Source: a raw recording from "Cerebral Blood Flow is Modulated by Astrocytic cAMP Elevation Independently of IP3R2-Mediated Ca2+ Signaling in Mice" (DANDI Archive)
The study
The authors ask whether a rise in astrocyte cAMP changes brain vessel diameter, and whether that needs calcium release through IP3R2. bPAC, a bacterial enzyme that makes cAMP under blue light, is expressed in mouse cortical astrocytes by AAV.

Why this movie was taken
It is one of many recordings made to compare IP3R2 wild-type and knockout mice given the same light pulse. This mouse is wild-type, female, 15 weeks, awake, with bPAC in astrocytes. Somatosensory cortex is seen from above with a one-photon macroscope. Astrocytes carry Pink Flamindo, which brightens as cAMP rises; vessels are dark and single cells are not resolved. Left: fluorescence at fixed contrast. Right: smoothed change from the first 18 s, black -12%, mid-grey none, white +12%. Blue light is on from 18.9 to 19.9 s; the even flash then is light leaking into the camera. The clip runs 0 to 119.2 s in 150 frames about 0.8 s apart, each averaging 4 raw frames, and is an excerpt of a longer recording. Blood volume, movement and bleaching also change brightness; motion and bleaching are uncorrected. Scale not recorded; the picture may be rotated or mirrored.

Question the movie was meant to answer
Does brightness over the cortex or along the vessels change after the blue-light pulse, and if so when, where and in which direction?

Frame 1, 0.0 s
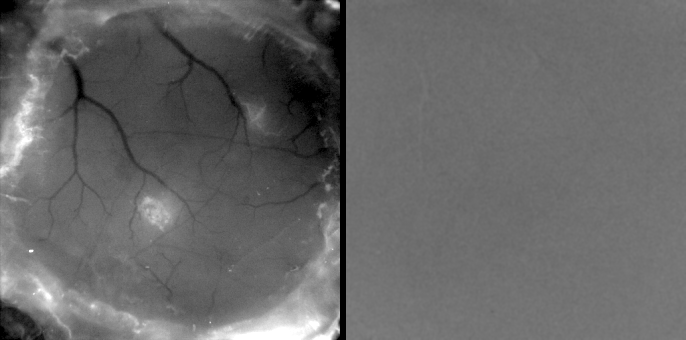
Astrocytes fill this patch of somatosensory cortex, and their endfeet wrap the vessels that branch down from the pial surface. There, ions and signalling molecules released by astrocytes can act on the smooth muscle and pericytes that set vessel diameter. In other work, noradrenaline and adenosine acting on Gs-coupled receptors are among the inputs that raise astrocyte cAMP. Here bPAC will bypass those receptors and make cAMP directly from ATP under blue light. Because this mouse is wild-type, IP3R2 calcium release remains available to any downstream response.

Pink Flamindo reports astrocyte cAMP as a diffuse glow pooled from many cells, while the branching pial vessels stay dark because their blood lacks sensor and haemoglobin absorbs light. Vessel dilation should therefore darken the picture, opposing a cAMP rise. Two bright patches, one beside a vessel branch, are probably sites of dense viral expression or altered tissue; brightness alone does not mean high cAMP.

The cortex is at rest, about 19 s before the pulse. The change map is nearly uniform and only a percent or two below the baseline average, with faint pale traces along a vessel that could reflect slight movement or a small calibre difference. No region shows a distinct cAMP signal.

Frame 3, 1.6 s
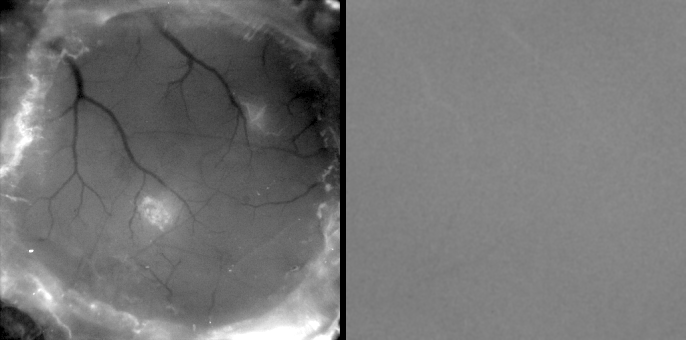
The cortex is still at rest, with no sign that the astrocytes have begun a cAMP response. Over 1.6 s the whole field drifts from a percent or two below the baseline average to about that average or slightly above it. A shift this small, fast and even is more likely to come from blood volume, slight movement or illumination than from cAMP building up in astrocytes, although Pink Flamindo alone cannot separate these.

The pial vessels briefly stand out as pale lines along both main branching trees at 0.8 s, then largely fade by 1.6 s. Because the paleness follows the vessels without an obvious dark partner edge, they may have been slightly narrower than their baseline average, so that less haemoglobin absorbed light; focus or movement could look similar. In other awake mice, vessel calibre fluctuates spontaneously. These traces came and went without blue light, so they set the background that any later vascular change must exceed.

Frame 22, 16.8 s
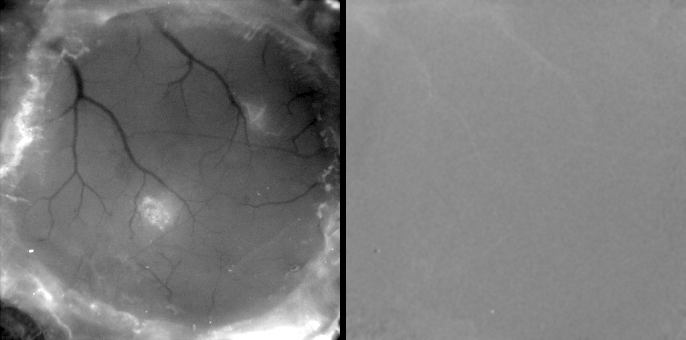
The resting vessels fluctuate around their average state, and the astrocytes still show no distinct cAMP response. Both main pial trees are pale at 4.0 s, slightly dark at 6.4 s, near neutral at 9.6 and 12.0 s, faintly dark at 14.4 s and pale again at 16.8 s. This two-way change supports the earlier idea of spontaneous calibre changes: smooth muscle probably contracts and relaxes over seconds, altering how much light-absorbing blood the vessels hold. Heartbeats are too fast to explain it, since each frame averages several. Because both trees change together, they may share a drive such as arousal, although a focus shift during movement could also do this.

The tissue signal also wavers by only a percent or two, ending slightly high, most clearly toward the upstream ends of the two trees. It rises and falls rather than building, so blood volume or movement explains it better than cAMP. The pulse is about 2 s away, and a vascular response must outlast or exceed these swings.

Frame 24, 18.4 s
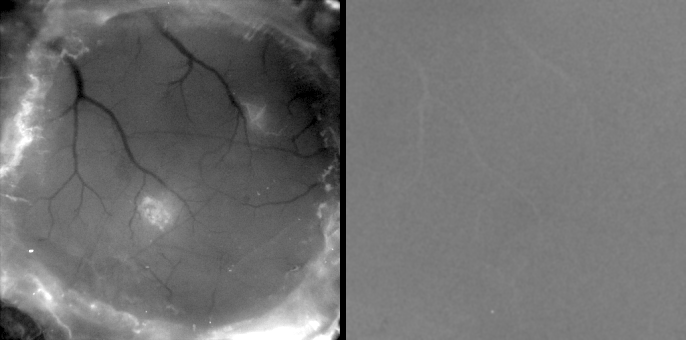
The astrocytes reach the last moment before the pulse with no sign of a cAMP rise. The slight tissue brightening falls back to about the baseline average by 17.6 s and stays there at 18.4 s. Pink Flamindo is therefore not climbing ahead of the light, and a drop this quick and even again points to blood volume, movement or illumination.

The pial trees lose their pale traces at 17.6 s and regain them at 18.4 s, this time while the tissue stays near neutral, so the vessel signal is at least partly separate from the field-wide wavering. Slight narrowing would let less haemoglobin absorb light. However, a reversal within about 0.8 s is fast for smooth muscle tone, so my earlier "probably" for contraction and relaxation was too strong: small movement or focus shifts are at least as likely. A convincing response to bPAC must persist across several frames.

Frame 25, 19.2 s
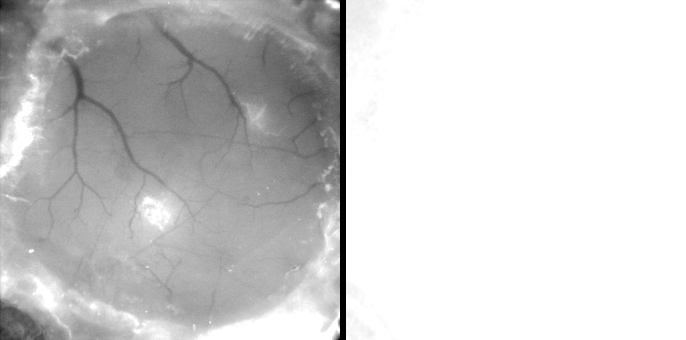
Blue light is now reaching the cortex, so bPAC in the astrocytes should be starting to make cAMP. In other work, its flavin domain absorbs the light and switches on the attached cyclase, which keeps turning ATP into cAMP for some seconds after the light ends. cAMP would then accumulate until phosphodiesterases break it down as fast as it is made.

None of this can be read from Pink Flamindo yet. Tissue, vessels and the rim around the window all brighten together within 0.8 s and push the change map past its white limit almost everywhere, as leaked blue light would. Even the blood-filled pial trunks, which carry no sensor, become lighter, so their paler look is not evidence of constriction. Both trees keep their course and show no obvious change in width, though a small calibre change would be missed. Any cAMP or vessel response has to be judged once the light is off.

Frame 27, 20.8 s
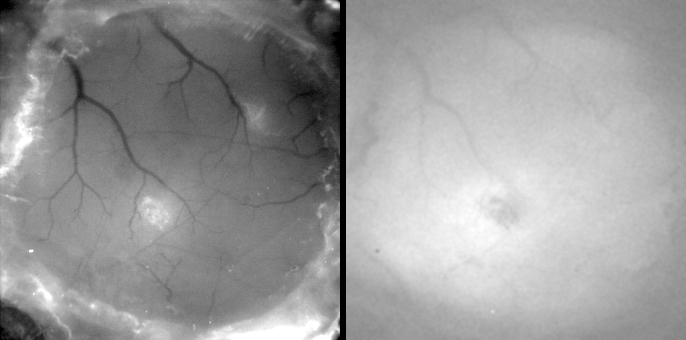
The astrocytes may now be showing their first cAMP rise. With the blue light off, Pink Flamindo across the window is 5 to 10% above baseline at 20.8 s, while the surrounding rim is only about 3% above. Leaked light alone would not leave this pattern. The increase is strongest around the large bright patch, perhaps because more bPAC or light reached the astrocytes there.

The signal is above the map's limit around the patch at 20.0 s and lower everywhere by 20.8 s. The earlier frame probably includes the pulse's end, since the rim falls too. Photoactivation of the sensor could add briefly: in R-GECO1, which shares Pink Flamindo's mApple core, it fades with a time constant of about a second [PMC3586699], whereas blue light alone barely changed Pink Flamindo in HeLa cells [PMC5544736]. A cAMP signal should outlast it. The patch brightens less in percent, but gains nearly as much absolute signal as its surroundings, so a bright, non-responding background diluting a normal rise explains it better than unresponsive tissue.

Both pial trees appear darker than nearby tissue but not clearly below baseline. Their blood has no sensor to brighten, so this is not yet evidence of dilation.

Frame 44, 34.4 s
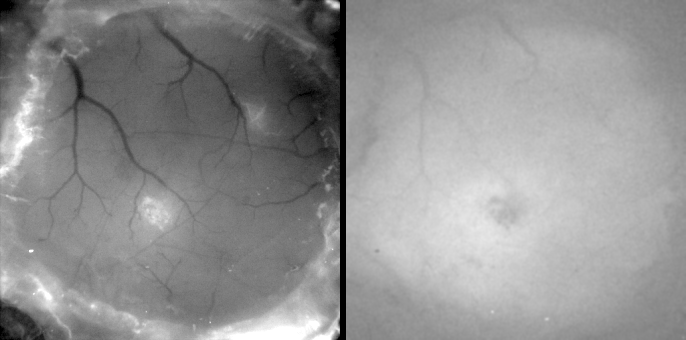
The astrocytes probably hold a raised cAMP level for at least 14 s after the pulse. Pink Flamindo stays several percent above baseline across most of the window, strongest around the large bright patch, while the rim stays near 2 to 3%. It peaks near 21.6 s, dips at 23.2 to 24.0 s, wavers by about a percent and is only slightly lower by 34.4 s. Leaked light cannot last this long, and in R-GECO1, built on the same mApple core, photoactivation fades within seconds [PMC3586699]. cAMP made early and cleared slowly by phosphodiesterases fits better.

The pial vessels meanwhile darken briefly on both trees. At 22.4 to 23.2 s, about 3 s after the light ends, the nearer tree is about 1.5% darker than adjacent tissue and the other tree up to 1.2%, against 0.5% at most before the light. Tissue dims slightly at the same time, so extra blood from a brief dilation would fit, although the vessels' shadows deepen without measurably widening. The darkening is too transient to come only from sensor-free blood failing to brighten. The lines are faint by 24.8 s and return more weakly at 30.4 and 34.4 s, so no sustained dilation is established. Blue light by itself dilates surface arterioles in mice without opsins [PMC5290324], so bPAC need not be the cause.

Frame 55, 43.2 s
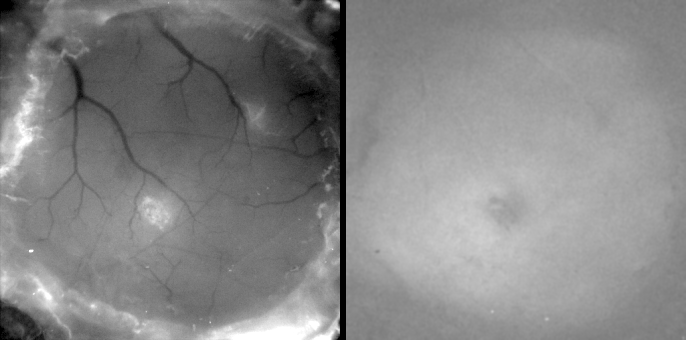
The astrocytes probably still hold raised cAMP 23 s after the pulse, but the signal is declining. Pink Flamindo stays above baseline across most of the window, strongest around the large bright patch, and eases unevenly: little lost by 36.0 s, lower by 36.8 s, partly recovered at 40.8 to 41.6 s, then a clearer drop by 43.2 s. Phosphodiesterases breaking down cAMP as bPAC turns off would fit the slow part. The last drop also dims the rim by nearly as much, so blood volume, focus or illumination probably explains most of it.

The pial vessels show no sustained dilation or constriction, but they do have one shared pale phase. The dark lines have almost gone by 36.0 s. At 40.0 s a pale line marks mainly one daughter branch of the nearer tree, when the tissue sits about a tenth of a pixel to one side, so a sideways shift may explain that trace. At 40.8 s the trunks of both trees and the nearer tree's two daughter branches are pale together while the tissue brightens, which a sideways shift does not explain; less blood in the vessels or a focus change would. By 43.2 s only faint mixed lines remain.

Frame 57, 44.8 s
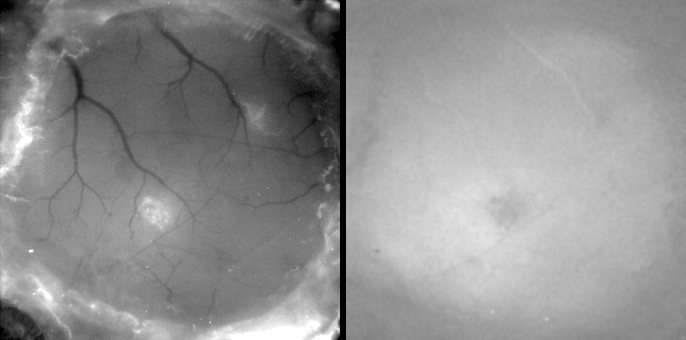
The astrocytes probably still hold raised cAMP about 25 s after the pulse, because most of the Pink Flamindo signal lost just before 43.2 s returns within 1.6 s. The recovery is about 2% across the window, and the rim also rises by about 1%. bPAC is unlikely to have restarted in the dark, so the dip and rebound are better explained by a passing change in blood volume, focus or illumination on top of a slowly falling signal. My last note was therefore right not to read the drop at 43.2 s as cAMP decline.

The pial trees both turn pale at 44.0 s as the tissue brightens, which would fit brief narrowing and less light-absorbing blood. By 44.8 s the nearer tree has mostly faded while the other's trunk stays pale, and a thin oblique vessel near the patch looks faintly dark. The tissue has hardly shifted sideways, but a focus change remains possible, and similar traces appeared before the light, so no sustained constriction is established.

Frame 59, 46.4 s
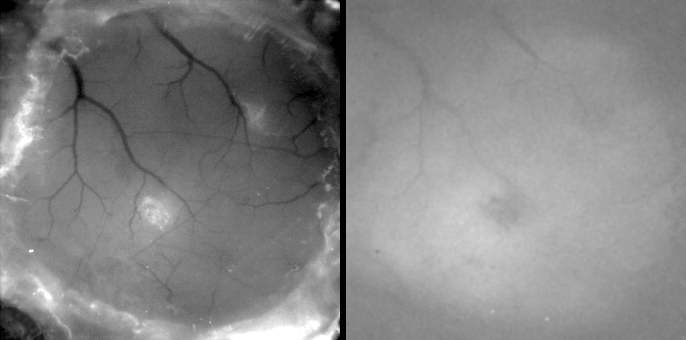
The pial vessels probably hold slightly more blood now, through brief dilation on top of the astrocytes' slowly falling cAMP signal. Both trees swing from pale or neutral at 44.8 s to dark by 45.6 s, first along one daughter branch of the nearer tree and the upstream trunk of the other. By 46.4 s the darkening also follows the differently angled sister branch, mostly without a pale partner edge. A sideways shift fits that poorly, although a focus change could still do it. In other awake mice, arousal or movement can drive such shared swings. Both trees also darkened before the light, so bPAC need not be the cause.

Pink Flamindo dims by a few percent across the window as the vessels darken, which extra haemoglobin would explain better than sudden cAMP breakdown. The signal remains above baseline, strongest around the large bright patch, so the rebound at 44.8 s was itself partly a passing low-blood phase.

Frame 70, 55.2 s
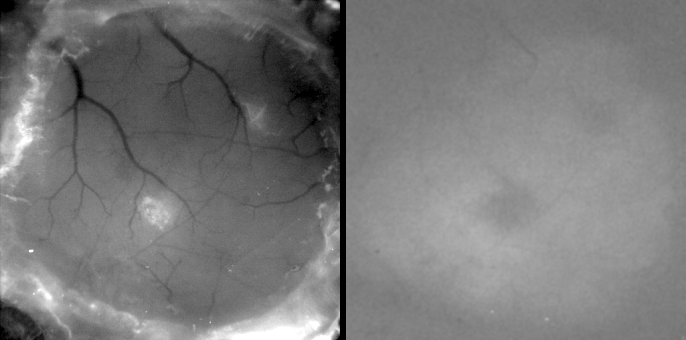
The astrocytes are probably losing their raised cAMP, about 35 s after the pulse. Pink Flamindo falls slowly across the window, with a small rebound at 51.2 s and a clearer drop by 55.2 s. It stays about 3% above baseline in the ring around the large bright patch and in the tissue farther downstream, but is near or slightly below baseline by the trees' upstream ends, where it is no higher than the rim. Phosphodiesterases outpacing the fading bPAC would fit; the rim's own decline adds bleaching or illumination drift.

The decline is fastest in the patch itself. It keeps about a fifth of its early rise at 55.2 s against a third in the ring, and the zone of weak signal now spreads beyond the patch's edge. The patch gained nearly as much absolute signal as its surroundings at first, so this is an earlier loss rather than a missing response. Faster cAMP clearance there would fit, as would local bleaching or extra blood.

The dark vessel lines have mostly gone by 48.0 s, so any dilation was brief. Because the tissue does not rebound as they clear, my last note leaned too heavily on extra blood to explain the dimming. The trees turn faintly pale at 51.2 s, and one upstream trunk is faintly dark at 55.2 s, within the earlier fluctuations.

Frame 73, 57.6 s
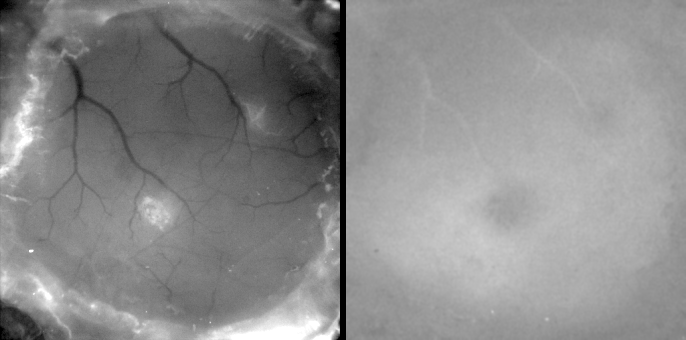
The pial vessels probably hold slightly less blood now, through a mild narrowing on top of the astrocytes' slowly declining cAMP signal. Both trees turn pale by 56.0 s, reversing the dark upstream trunk at 55.2 s. They remain pale through 57.6 s, when both upstream trunks stand out most. The paleness follows differently angled branches without an obvious dark partner edge, so a sideways shift fits poorly, although a focus change could do it. Similar pale phases occurred before the light, so this is not yet a response to bPAC.

Pink Flamindo rebounds across the window by 56.0 s, pauses, then rises again by 57.6 s. The rim brightens by about as much, so lower blood volume, focus or illumination is likelier than renewed cAMP synthesis in the dark. The clearer drop at 55.2 s was therefore mostly transient and should not count as cAMP loss. The signal still persists most strongly around the large patch, while both bright patches lag their surroundings. Because both gained nearly as much absolute signal as their neighbours early on, earlier loss of signal there fits better than tissue that never responded.

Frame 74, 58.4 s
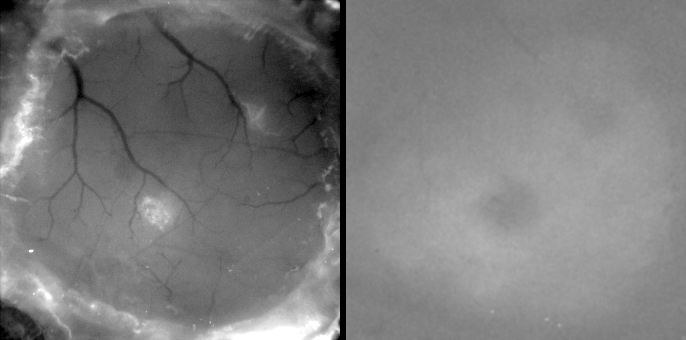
The pial vessels have lost their pale phase within 0.8 s, so they show no lasting constriction. Both trees fade almost into the surrounding tissue, and the trunk of the tree leading to the smaller bright patch is now faintly dark. Blood may have refilled slightly narrowed vessels, but this is fast for smooth muscle relaxing, so a focus or brightness change is at least as likely. My "probably" for narrowing at 57.6 s was therefore too strong.

The astrocytes probably keep a small cAMP elevation nearly 40 s after the pulse. Pink Flamindo drops by about two percent across the window and the rim dims by nearly as much, undoing the last rebound. Phosphodiesterases would not clear cAMP so abruptly and evenly, so blood volume, focus or illumination explains the step better. What remains is still strongest around the large patch and near baseline by the trees' upstream ends, the same pattern as the slow decline.

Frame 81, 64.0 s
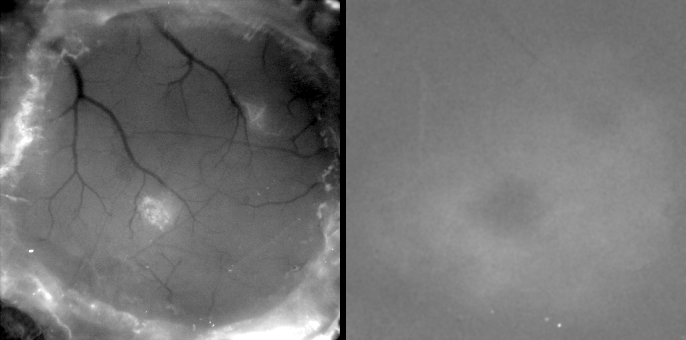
The astrocytes are probably still losing their raised cAMP, about 44 s after the pulse. Pink Flamindo holds through 60.0 s, then slides over the next 3 to 4 s and levels off by 64.0 s, with no rebound to the 58.4 s level. The ring around the large bright patch remains a percent or two above baseline, while the patch itself is back at baseline and the weak zone around it has spread further. Phosphodiesterases outpacing any remaining bPAC activity would fit, working fastest in and near the patch. The tissue by the trees' upstream ends is now about 1% below baseline, but so is the rim, so bleaching or illumination drift lowers the whole field; relative to the rim, only the upstream tissue has lost its elevation.

The pial vessels show no shared calibre change. Both trees are faintly dark at 60.8 s, but by 62.4 s and again at 64.0 s the nearer tree is faintly pale, clearest along its trunk and one daughter branch, while the other tree's trunk stays faintly dark. The tissue has not shifted sideways enough to explain opposite signs, so the two trees may hold slightly different blood, although the traces are no larger than those before the light.

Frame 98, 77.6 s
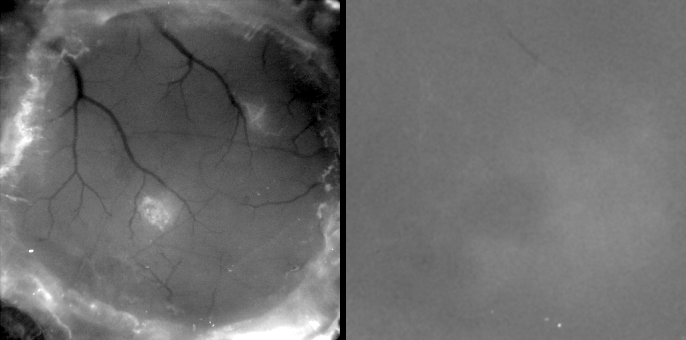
The astrocytes have probably lost most of their raised cAMP by about 58 s after the pulse. Pink Flamindo falls unevenly, with brief field-wide rebounds at 72.0 and 74.4 s. The ring around the large bright patch fades mainly on the side toward the nearer tree, where tissue is now about 1% below baseline; a weak elevation remains on the far side of the patch. The patch reached baseline first, so the contrast with its surroundings shrinks as they follow. Phosphodiesterases clearing cAMP would fit, sooner in some regions than others. The rim is also more than 1% below baseline, so bleaching or illumination drift explains the dip.

The nearer tree is pale through most of this interval, most clearly at 71.2 to 72.0 s and 74.4 s, with near-gaps at 68.8, 72.8 and 76.0 s. Its shadow is a few percent shallower and, in the trunk and one daughter branch, a few percent narrower than before the light. Defocus would make a shadow shallower but wider, so slightly less blood in this tree fits better. The other trunk carries a thin dark line along one margin, except when it pales at 72.0 s and partly at 74.4 s. Slight one-sided widening could do that, but the line is too small to settle.

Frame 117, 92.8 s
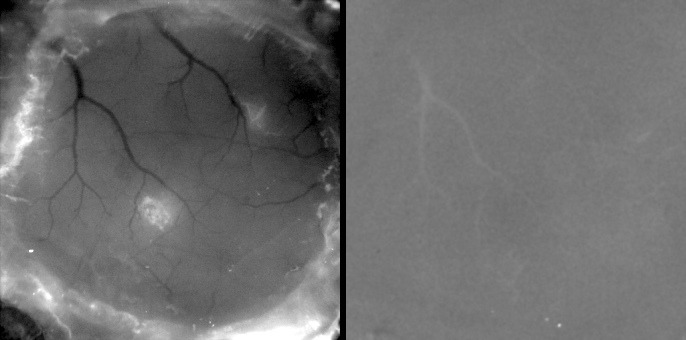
The nearer pial tree may stay mildly narrowed as the astrocytes finish losing their cAMP signal, more than 60 s after the pulse. It is faintly pale from 78.4 s, strongest at 89.6 to 90.4 s at about 1% above adjacent tissue, then weaker but still pale at 92.8 s. The paleness follows differently angled branches without an obvious dark partner edge and lasts longer than earlier swings. The shadow is 5 to 10% shallower than before the light and up to 5% narrower, so less blood fits better than defocus, which would widen it. The other tree joins only at 89.6 to 91.2 s and has mostly faded by 92.8 s. That peak coincides with brightening of tissue and rim, so a focus or illumination change may add to it, and a shared constriction is not established.

Pink Flamindo's remaining elevation beyond the large patch fades until the window is almost uniform, about 1% below baseline like the rim, consistent with phosphodiesterases having cleared the cAMP. The dark line on the other trunk vanishes by 89.6 s, which weakens my suggestion of slight widening there.

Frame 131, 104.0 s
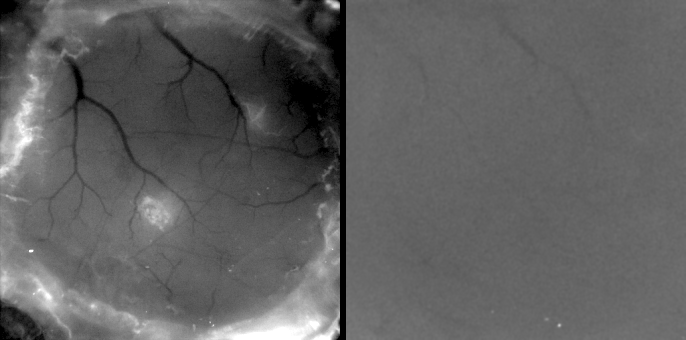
The nearer pial tree keeps its mild paleness through most of this interval, then loses it. It nearly fades at 95.2 to 96.0 s, and both trees peak together at 98.4 s, when fine branches beyond the large patch join in. Such a widespread, one-signed change fits less haemoglobin in the vessels, although a focus change could contribute. The paleness then declines unevenly among the nearer tree's branches, without enough sideways tissue movement to explain it. By 104.0 s both trees are faintly dark, as before the light, and so hold slightly more blood. The nearer tree's long pale phase is the best candidate for a late constriction, but it cannot be tied to bPAC, because slow spontaneous changes were sampled for only 18 s before the pulse.

The astrocytes show no remaining cAMP elevation 84 s after the pulse. Pink Flamindo falls to a few percent below baseline by 104.0 s, with no ring around the large patch. The rim dims too, so blood volume, focus, bleaching or illumination explains this better than cAMP dropping below rest.

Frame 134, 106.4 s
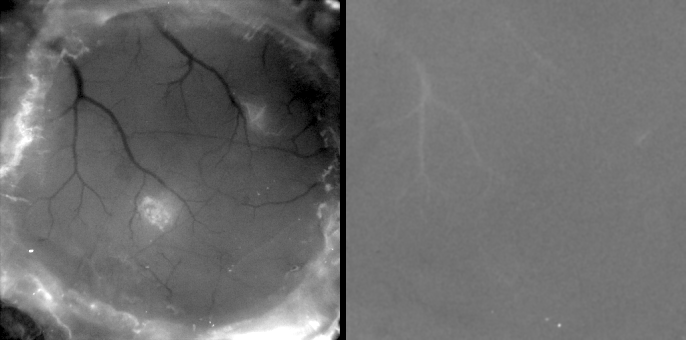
The pial vessels swing back to holding slightly less blood, most clearly in the nearer tree. That tree loses its faint darkness by 104.8 s, when the other trunk is still faintly dark. By 105.6 s the nearer tree's trunk and both daughter branches are pale, and by 106.4 s a side branch stands out too, while the other tree shows only a faint upstream trace. The same sign on differently angled branches, without an obvious dark edge, fits mild narrowing better than a sideways shift, although a focus change could do it. The darkness at 104.0 s was therefore a brief interruption of the nearer tree's pale phase rather than its end. The swings are unevenly spaced and only sometimes shared by the other tree, so they establish neither a rhythm nor a link to bPAC.

Pink Flamindo recovers by a percent or two but stays slightly below baseline, with no ring around the large patch. The rim recovers as well, so lower blood volume, focus or illumination explains this better than new astrocyte cAMP.

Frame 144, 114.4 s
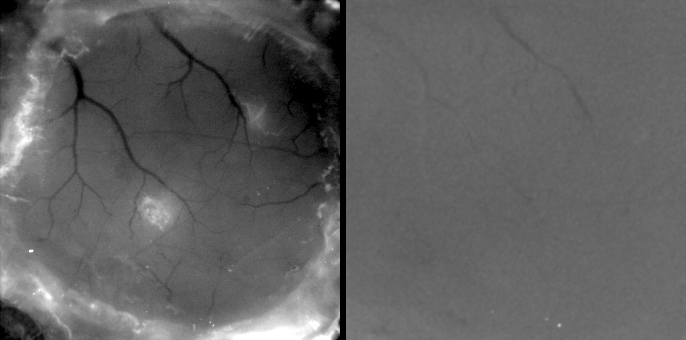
The pial vessels swing between holding slightly less and slightly more blood, with no steady shared constriction. Both trees are pale at 108.0 s, when fine branches of the nearer tree join in. By 109.6 s both upstream trunks are faintly dark, and the other trunk is still dark at 110.4 s. Both trees are pale again from 112.0 to 112.8 s, and by 114.4 s the other trunk is clearly dark and one daughter branch of the nearer tree faintly so. Two swings in about 6 s, with reversals within 1.6 s, favour focus, brightness or a passing blood-volume change, perhaps linked to the awake mouse's behaviour, over slow smooth muscle tone driven by astrocyte cAMP.

Pink Flamindo rises and falls with the vessels, from slightly above baseline at 112.8 s to a few percent below at 114.4 s. The rim follows and no ring returns around the large patch, so renewed astrocyte cAMP is unlikely.

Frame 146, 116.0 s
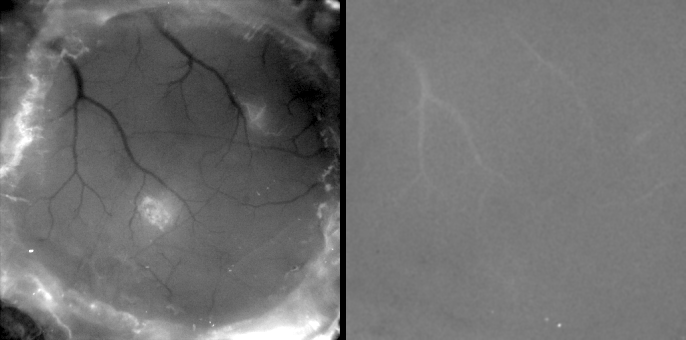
The pial vessels swing back to holding slightly less blood, again within 1.6 s. The nearer tree leads: its trunk and both daughter branches are pale by 115.2 s, while the other trunk has only lost its darkness. By 116.0 s that trunk is pale too, along with a separate vessel toward the far edge of the window. Paleness on so many differently angled vessels, without a clear dark partner edge, fits less light-absorbing haemoglobin better than a sideways shift. The lag between trees argues against a uniform change in illumination, although a focus change across a tilted cortex could produce it. The speed still argues against a slow constriction driven by astrocyte cAMP, and the swing resembles those before the light.

Pink Flamindo climbs by a few percent to about baseline across the window, with no ring around the large patch. Falling blood volume or movement probably lets more sensor light through; nothing suggests that the astrocytes are making cAMP again.

